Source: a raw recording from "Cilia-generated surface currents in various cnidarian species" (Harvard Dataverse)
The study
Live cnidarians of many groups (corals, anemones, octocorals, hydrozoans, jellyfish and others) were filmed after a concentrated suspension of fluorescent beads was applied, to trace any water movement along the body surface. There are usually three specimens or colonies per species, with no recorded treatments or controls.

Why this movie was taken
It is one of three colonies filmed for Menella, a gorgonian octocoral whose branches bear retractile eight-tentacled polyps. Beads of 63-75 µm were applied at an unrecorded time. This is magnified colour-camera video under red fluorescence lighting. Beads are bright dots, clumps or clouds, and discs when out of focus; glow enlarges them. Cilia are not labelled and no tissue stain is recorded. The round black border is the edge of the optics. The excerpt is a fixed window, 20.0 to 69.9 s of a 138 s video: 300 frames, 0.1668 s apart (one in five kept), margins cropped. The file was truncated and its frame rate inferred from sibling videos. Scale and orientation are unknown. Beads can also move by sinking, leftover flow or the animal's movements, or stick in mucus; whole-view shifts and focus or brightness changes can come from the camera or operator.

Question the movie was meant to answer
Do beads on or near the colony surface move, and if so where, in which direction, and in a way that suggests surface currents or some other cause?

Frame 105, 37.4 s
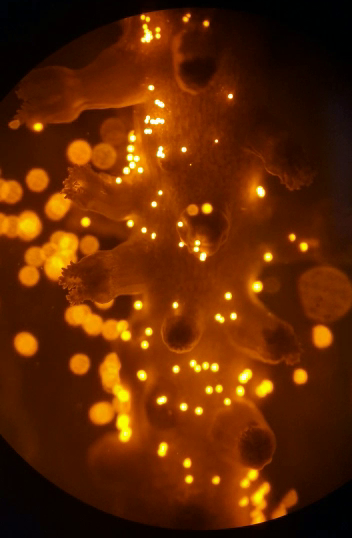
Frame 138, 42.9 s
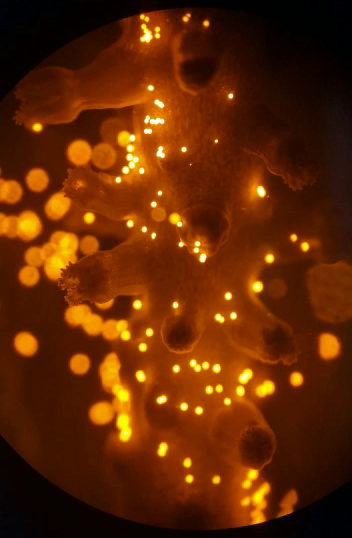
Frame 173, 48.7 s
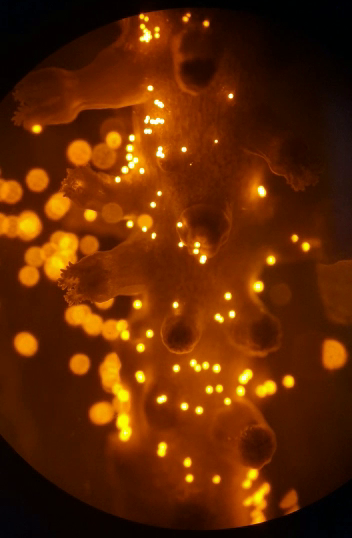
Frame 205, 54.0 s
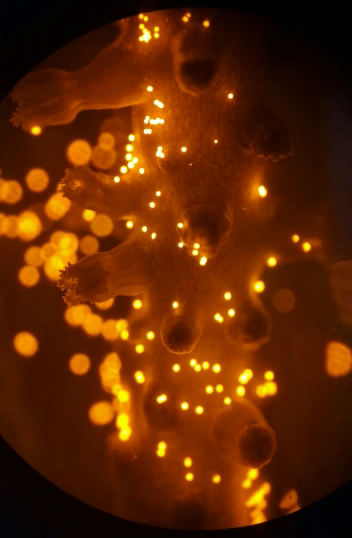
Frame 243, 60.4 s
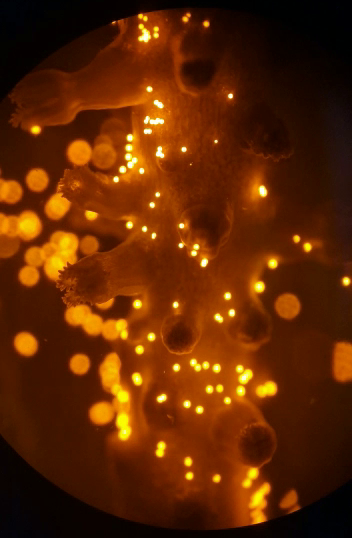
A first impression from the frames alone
The second withdrawal skips nearer polyps. Seen in frames: one polyp withdraws from about 47.5 s and the frilled polyp on the same flank from about 50.5 s. Several polyps lie closer to the first one: the front-facing mound beside it, the bead-bearing mound, and the polyp farther along the same flank in the other direction. None visibly withdraws. Known: colonial conduction through nerve nets occurs in octocorals and can be local or patchy. Inference: simple spread that weakens with distance would recruit nearer neighbours first, so the pattern favours independent triggers, selective pathways, or higher responsiveness in polyps that were more extended. The already mound-like polyps may have had little left to withdraw, which weakens the test.

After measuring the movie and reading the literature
Second coral polyp withdrawal skips already-contracted neighbours
On one gorgonian branch two polyps pulled in three seconds apart while three closer polyps stayed still, but those closer ones already looked contracted, so the movie cannot show whether a signal passed between polyps or skipped any.

First what is missing: nothing was touched, no nearer polyp was clearly extended, and no withdrawal recurs in the other two colonies. The movie cannot test how withdrawal spreads.

A gorgonian polyp can stand out with tentacles spread or draw down into a low mound. Here polyp A on the right flank first moves in frame 167 (47.7 s) and the frilled polyp B in frame 185 (50.7 s), 3.0 s later. Both are abrupt, rising from about 0.15 to 3-4 px per frame.

The reader's geometry holds: M1 (91 px), P5 (104 px) and M2 (138 px) lie nearer to A than B does (177 px), and 3 of 3 do not visibly withdraw. M1 shifts under half a pixel with A. Beads stuck between them shift too, from 2.5 px at 47 px to 0.30 px beside M1, so a passive tug fits. P5 shifts about 0.6 px some 2 s after B starts; a weak contraction is not excluded.

The inference is weaker. M1 and P5 are ringed dark discs in every frame viewed, as A is after withdrawal, and M2 is a rimmed mound. They probably had little left to withdraw, although a polyp seen end-on could look similar. Of the five clearly extended polyps, B is the nearest to A. The sequence therefore does not contradict spread that weakens with distance. L3, extended at 192 px on the other side, keeps drifting through both events, which speaks mildly against simple spread; a flank-restricted signal still fits.

The numbers decide little. A blurred lobe shortened at about 38 s; three events at random would include a pair within 3.0 s in 32% of cases. My own account, that extended polyps are the ones that withdraw, is no better proven: 2 of 2 withdrawals among 5 extended of 9 polyps arises by chance in 28%. L2 and L3 also made small earlier inward steps without withdrawing. Specks pass near A and B, but contact is not seen.

Could the data handling produce this? Not the withdrawals: drift is at most 0.5 px and no frames repeat. But projection hides depth, surface distance and end-on polyps, and the 50 s excerpt of a 138 s video hides earlier contractions of the mounds. Keeping one frame in five limits onset times to about 0.17 s.

The source passages read describe no withdrawal order. Retraction with colonial conduction is known in a sea pen. What is left is one timed pair in one colony: a real observation, with its cause untested.

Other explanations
1. Local spread from A to B along one flank, nerve-borne or by mechanical pull, with the mounds unable to show it: about 25%. For: same flank, 3.0 s lag, B is the nearest clearly extended polyp. Against: L3 at a similar image distance did not respond; one pair only; bead shifts beyond 160 px have a median of only 0.06 px, so a strong pull at B is not seen.
2. A shared outside trigger (beads, debris, small drifting or swimming particles): about 18%. For: specks pass near A (frames 160-166) and near B (frames 169-175). Against: no contact seen; large beads stay clear of A's tip in projection; specks cross the lower-left lobe at frames 180-210 without a withdrawal. Depth is unknown.
3. Selective conduction past nearer polyps that could have responded: about 5%. Nothing shows that they could.
4. Camera, focus or frame artefact: about 2%.

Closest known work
Nearest opened: PMC13245900, sea pen Pennatula phosphorea. Mechanical stimulation gives immediate polyp retraction and light waves along the colony, attributed to the mesogleal nerve net. Same: octocoral polyp retraction and colonial conduction. Differs: stimulated sea pen; no skipped neighbours. Left as new: only a single unstimulated pair of withdrawals in Menella, with its timing and positions.
PMC13111671 (opened; source paper): same animals and method, octocoral motility in general terms, no analysis of withdrawals in the parts read.
PMC8795188 (opened): stony coral Stylophora pistillata; sediment or microplastic nearly doubled the proportion of retracted polyps in the first hour. Differs: stony coral, hourly scoring, no order among polyps.
PMC6625502 (opened, passages only): red coral open-polyp area from 3 images/min; no spread between polyps in those passages.
PMC10533100 (not opened): sea pen light control.
Eight searches on octocoral withdrawal, conduction or polyp coordination returned no title or opening describing skipped nearer polyps; older physiology papers may lie outside this collection.

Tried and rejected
A first template track diverged from a sign error and was discarded; a check replaces it. A whole-frame block-flow scan was dominated by drifting beads and, in colony 2, noise, so it was not used to count withdrawals. An apparent second lower-left event at frames 193-199 is a particle crossing the lobe. M2's flow peak at frames 94-106 coincides with a bead pair drifting past it. L1's flow peaks at frames 46-67 match a block-to-block moving object. L2 steps about 2.3 px inward near frame 50 and L3 makes a smaller inward step near frame 138; in the crops the tentacles stay out, so neither was counted as a withdrawal, but small contractions of extended polyps cannot be excluded. A hidden contraction of M1 was tested against stuck beads and a passive tug fits better; P5's shift stays open. The earlier report's 60% for the leading account and 'partly supported' were lowered after the count tests in a check.

